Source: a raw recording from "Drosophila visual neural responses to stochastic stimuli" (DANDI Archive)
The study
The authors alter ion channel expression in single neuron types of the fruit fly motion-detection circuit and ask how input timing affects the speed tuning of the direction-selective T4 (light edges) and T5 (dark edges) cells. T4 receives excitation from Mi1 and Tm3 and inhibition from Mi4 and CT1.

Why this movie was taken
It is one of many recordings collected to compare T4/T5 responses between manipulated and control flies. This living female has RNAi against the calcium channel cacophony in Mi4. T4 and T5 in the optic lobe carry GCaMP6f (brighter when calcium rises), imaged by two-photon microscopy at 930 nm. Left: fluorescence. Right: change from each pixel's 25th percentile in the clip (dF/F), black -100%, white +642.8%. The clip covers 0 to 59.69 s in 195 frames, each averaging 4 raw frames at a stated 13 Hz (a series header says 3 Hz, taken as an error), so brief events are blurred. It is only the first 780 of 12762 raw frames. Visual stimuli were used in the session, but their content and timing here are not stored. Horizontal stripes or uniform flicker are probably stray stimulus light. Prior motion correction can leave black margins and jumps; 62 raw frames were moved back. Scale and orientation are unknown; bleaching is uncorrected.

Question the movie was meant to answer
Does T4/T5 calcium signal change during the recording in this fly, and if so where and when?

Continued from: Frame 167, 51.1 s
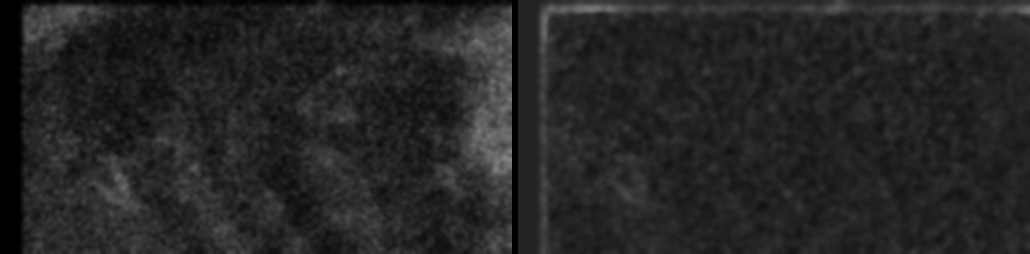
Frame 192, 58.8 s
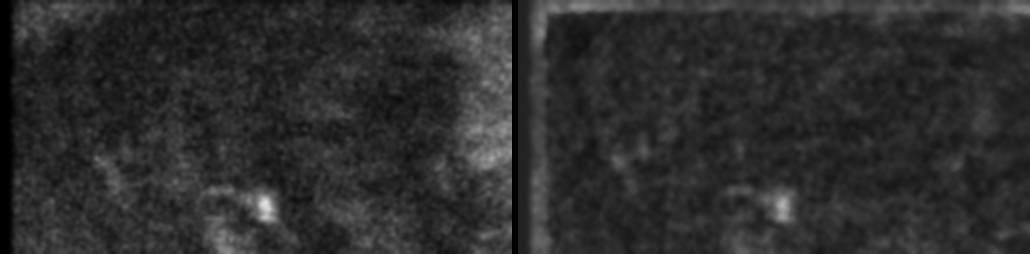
T4/T5 processes begin a fifth calcium response after a rest from 52.3 to about 57.2 s. A small spot near the deep edge rises at 57.5 s; by 57.8 s it is clearly bright with a neighbouring patch on its corner side, and it stays intense through 58.8 s in GCaMP6f and dF/F, with a fainter arm arching toward the corner side. The dense flank barely changes in dF/F, so displacement doesn't explain the rise; calcium entry into neighbouring branches or terminals probably does.

The uniform background starts to rise at about 57 s, so this is probably another ON stimulus, 11 to 12 s after the fourth response began with falling light. The group lies about where a deep spot and patches rose at 8.9 to 10.5 s, also as the light came up, and it holds its place for over a second instead of being handed on. Processes here may therefore answer the start of brightening or another motion direction. The second field shows at most a weak deep rise at 58.2 s.

The looped corner-side group is faint by 52.3 s and weakly raised again at 58.8 s; focus or displacement still could explain it. Whether weakened Mi4 inhibition shapes these responses needs controls and stimulus timing.

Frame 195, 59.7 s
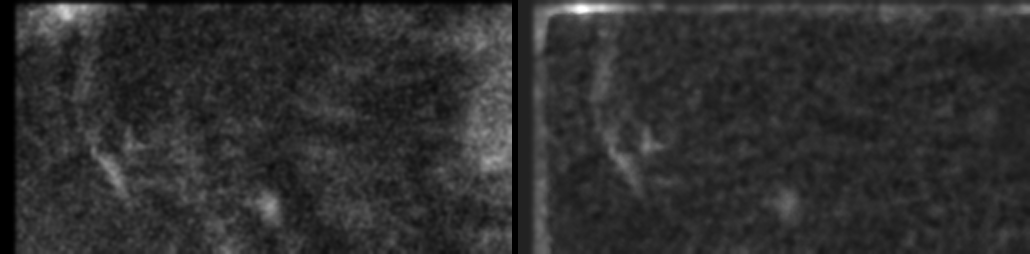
T4/T5 calcium in the deep group peaks by about 59.1 s and then falls in place. The intense spot briefly gains a shallow shoulder, then weakens at 59.4 s and is a soft patch by 59.7 s, while its arc disappears. That is fast enough for GCaMP6f decay after drive ends. No neighbouring group takes over, so this is not yet a travelling front.

Meanwhile the looped corner-side group proves to be at least partly the lower end of the curved strand, which becomes visible along its length by 59.4 s; a small side branch and the corner then brighten. The same order, deep spot, then curved strand, then corner, opened the first response between about 9 and 11 s, also under rising light. Its recurrence suggests the same stimulus phase, although the dense flank changes outline slightly and the corner touches the displacement margin, so a focus shift could contribute.

The clip ends with the background light still rising and the response unfinished. T4/T5 calcium has risen in five brief episodes roughly 10 to 14 s apart, at each change of the light, so they are most likely visually driven; Mi4's contribution cannot be judged without controls and stimulus timing.

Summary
T4 and T5 detect moving light and dark edges. T4 combines Mi1 and Tm3 excitation with Mi4 and CT1 inhibition, and cacophony knockdown should weaken Mi4 release. GCaMP6f reports the resulting calcium in T4/T5 but not Mi4 release itself.

These cells were mostly quiet, with five brief calcium episodes. In four of them neighbouring processes brightened and dimmed in turn, in two arbor fields roughly in step: toward one edge of the imaged neuropil (called "deep" here, although orientation is unknown) at about 11 to 14 s and 23 to 25.5 s, and away from it at 34 to 37 s and 46 to 48.6 s. A deep group and the curved strand also rose at 9 to 11 s, before the first front, and again from 57.5 s to the clip's end.

Each episode came with a slow, uniform change in background: rising from about 8.5, 32.5 and 57 s, falling from about 21.5 and 47 s. It adds nearly equally to dim and bright tissue and follows the same time course in control and other Mi4-knockdown flies, so it is probably stray screen light. The likeliest reading is a bright then a dark edge moving one way, then the same pair moving the other way. Calcium usually cleared from each group within about a second.

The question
Yes, T4/T5 calcium changes, locally and transiently, and almost certainly with the visual stimulus. The main field is bright at 12.6, 24.6, 35.4 and 47.4 s, and dF/F rises with it. The second field joins every front, strongly at 13.2, 24.9, 34.5 and 48.0 s, weakly at 35.4 to 36.3 s. The dense flank changes far less. The 30 to 45% dF/F plateaus between episodes are mostly stray light, not calcium.

T4 versus T5 identity is inferred only from the direction of the light change, and exact stimulus timing is not stored. Tissue shifts and missing scans obscure some moments, including the dark band at 0.0 s and the blank margins at 35.4 s. Two control recordings also show travelling responses at these light changes, so the fronts do not need the knockdown; whether it changed their size or speed tuning cannot be judged here.

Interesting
1. The same region carried fronts in opposite directions (toward the deep edge at 12 and 24 s, away at 35 and 47 s). Different T4/T5 subtypes with overlapping processes may have been recruited, or one subtype may respond both ways. A control fly shows the same two-and-two reversal, so weakened Mi4 inhibition is not needed to explain it. I am sure of the reversal, unsure of its cause. Test with subtype-specific GCaMP and opposite edges in knockdown and control flies.

2. Fronts ran in the same direction while the light rose (12, 35 s) and while it fell (24, 47 s). T4 and T5 with matching direction preference and shared retinotopy would do this. Confidence is moderate, because polarity rests on stray light. Test with separate T4 and T5 lines and recorded stimulus times.

3. The deep group and then the curved strand and corner rose at 9 to 11 s and again at 57.5 to 59.7 s, both as light came up. It could be a distinct response to the start of brightening or to another direction, with the strand an axon or neurite carrying calcium, though tissue shifts may bring the strand into focus. Confidence is moderate for the deep group, low for the strand. Test with a calcium-insensitive red label, faster imaging and single-cell tracing.

